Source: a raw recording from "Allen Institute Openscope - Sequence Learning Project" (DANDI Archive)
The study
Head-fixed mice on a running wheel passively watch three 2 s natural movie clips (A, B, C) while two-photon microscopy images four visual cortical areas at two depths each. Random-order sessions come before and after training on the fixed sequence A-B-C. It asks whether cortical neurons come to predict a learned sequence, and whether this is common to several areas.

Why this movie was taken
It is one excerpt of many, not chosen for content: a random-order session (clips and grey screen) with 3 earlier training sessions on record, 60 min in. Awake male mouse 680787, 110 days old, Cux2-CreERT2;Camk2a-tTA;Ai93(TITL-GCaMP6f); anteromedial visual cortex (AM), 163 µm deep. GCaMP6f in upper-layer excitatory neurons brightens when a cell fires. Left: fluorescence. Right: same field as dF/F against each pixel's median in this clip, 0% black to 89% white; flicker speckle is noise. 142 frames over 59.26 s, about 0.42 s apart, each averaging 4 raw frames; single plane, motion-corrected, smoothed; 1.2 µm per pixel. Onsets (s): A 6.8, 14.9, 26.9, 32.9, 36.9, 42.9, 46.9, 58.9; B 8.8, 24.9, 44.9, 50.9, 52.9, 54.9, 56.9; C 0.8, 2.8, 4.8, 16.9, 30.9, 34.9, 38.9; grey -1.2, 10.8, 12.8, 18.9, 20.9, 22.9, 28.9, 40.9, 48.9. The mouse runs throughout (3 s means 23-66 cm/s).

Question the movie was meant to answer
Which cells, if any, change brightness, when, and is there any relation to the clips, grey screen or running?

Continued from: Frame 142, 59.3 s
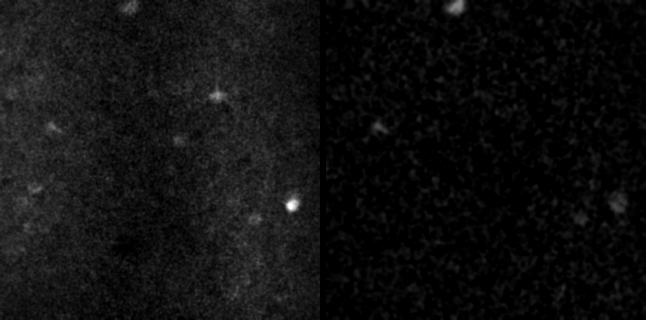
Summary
Upper-layer excitatory neurons of AM integrate visual, recurrent and state-related input. Their spikes admit calcium, which GCaMP6f reports and pumps then clear. Here, activity was sparse and mostly asynchronous. The multi-branched neuron fired three bursts, two strong (6.3-7.1 and 49.2 s) and one weaker (41.2-41.6 s), separated by long quiet spells. The central neuron was active at the start, surged at 1.7 and 5.5 s, then burst at 35.3 s and kept reloading calcium until about 41 s. The bright edge neuron fired many separate bouts during clips and grey, with its longest quiet spells near 38-42.5 and 48-51.5 s. Three neighbouring cells at the opposite edge took shorter turns: a larger one (5.0, 28.6 s), an outer ring-shaped one (such as 10.9, 21.0, 25.2, 53.4 s) and an inner ring-shaped one (34.5, 44.6, 48.8, 51.3 s). Strong bursts often lit soma and dendrites together, probably through back-propagating spikes, and thin branches then cleared before somata. No network-wide wave accompanied any clip or grey onset. Quiet cells may still have fired: in this mouse line, even at high resolution, only about 40% of single spikes were detected (PMC8060029).

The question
Partly. The movie shows clearly which cells change and when, but mostly does not establish what drives them. The best clip candidate is the inner ring-shaped cell, which rose 1.6-1.9 s into A in three of seven complete showings (34.5, 44.6, 48.8 s). In two other recordings of this field, 7 and 9 days earlier with the mouse almost still, the cell at the same position made its largest rise 1.7 s into an A, though in only one of six and one of eight showings. It is therefore an unreliable late-A preference, and its strongest burst here (51.3 s) came early in B. The outer ring-shaped cell rose early in four of seven Bs (25.2, 53.4 s, weakly 55.5 and 57.2 s) and the central neuron 0.4-0.9 s into four of seven Cs (1.7, 5.5, 35.3, 39.5 s), but both also fired under other stimuli and neither preference appeared in the earlier recordings. The multi-branched neuron was active just after two grey onsets (41.2, 49.2 s), but its first burst began during C. Several edge-neuron bouts began in grey or just before a clip, so no clip explains it. Continuous running cannot explain the differing times, and overall activity did not follow the 3 s running means (rank correlation -0.30, p about 0.2). Random order and few repeats leave prediction unanswered.

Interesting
1. Dendrites lost calcium before the soma after all three multi-branched bursts. Proximal dendrites lost 60-87% of their signal in one 0.42 s step, while the soma, once below the display ceiling, took roughly 0.5-1.2 s to halve. Faster extrusion from thin branches is likely. The field stayed sharp and in register, so I am confident of the order. Faster imaging would test whether clearance or a longer somatic spike train sets the difference.

2. A distant process lit with the central neuron across an unlit gap at 1.7, 5.5, 35.3 and 37.0 s. It is probably a branch of the same cell that leaves the plane, because the pairing repeats, though a reliably coactive neighbour is possible. A high-resolution z-stack or sparse dye fill would show whether they connect.

3. The edge neuron was well above its floor in about two thirds of frames, so its median is inflated and dF/F hides some of its firing. Seven days earlier the matching position was dim and steady, which favours a change in activity over fixed high expression, though that plane was 6 µm deeper. Aberrant activity is known in GCaMP6 lines but was rare in this genotype (1 of 7 mice, PMC5604087), and no field-wide flash occurs here. Targeted electrical recording, baseline tracking at matched depth and post hoc staining for indicator level and nuclear filling would distinguish high firing from poor calcium handling.

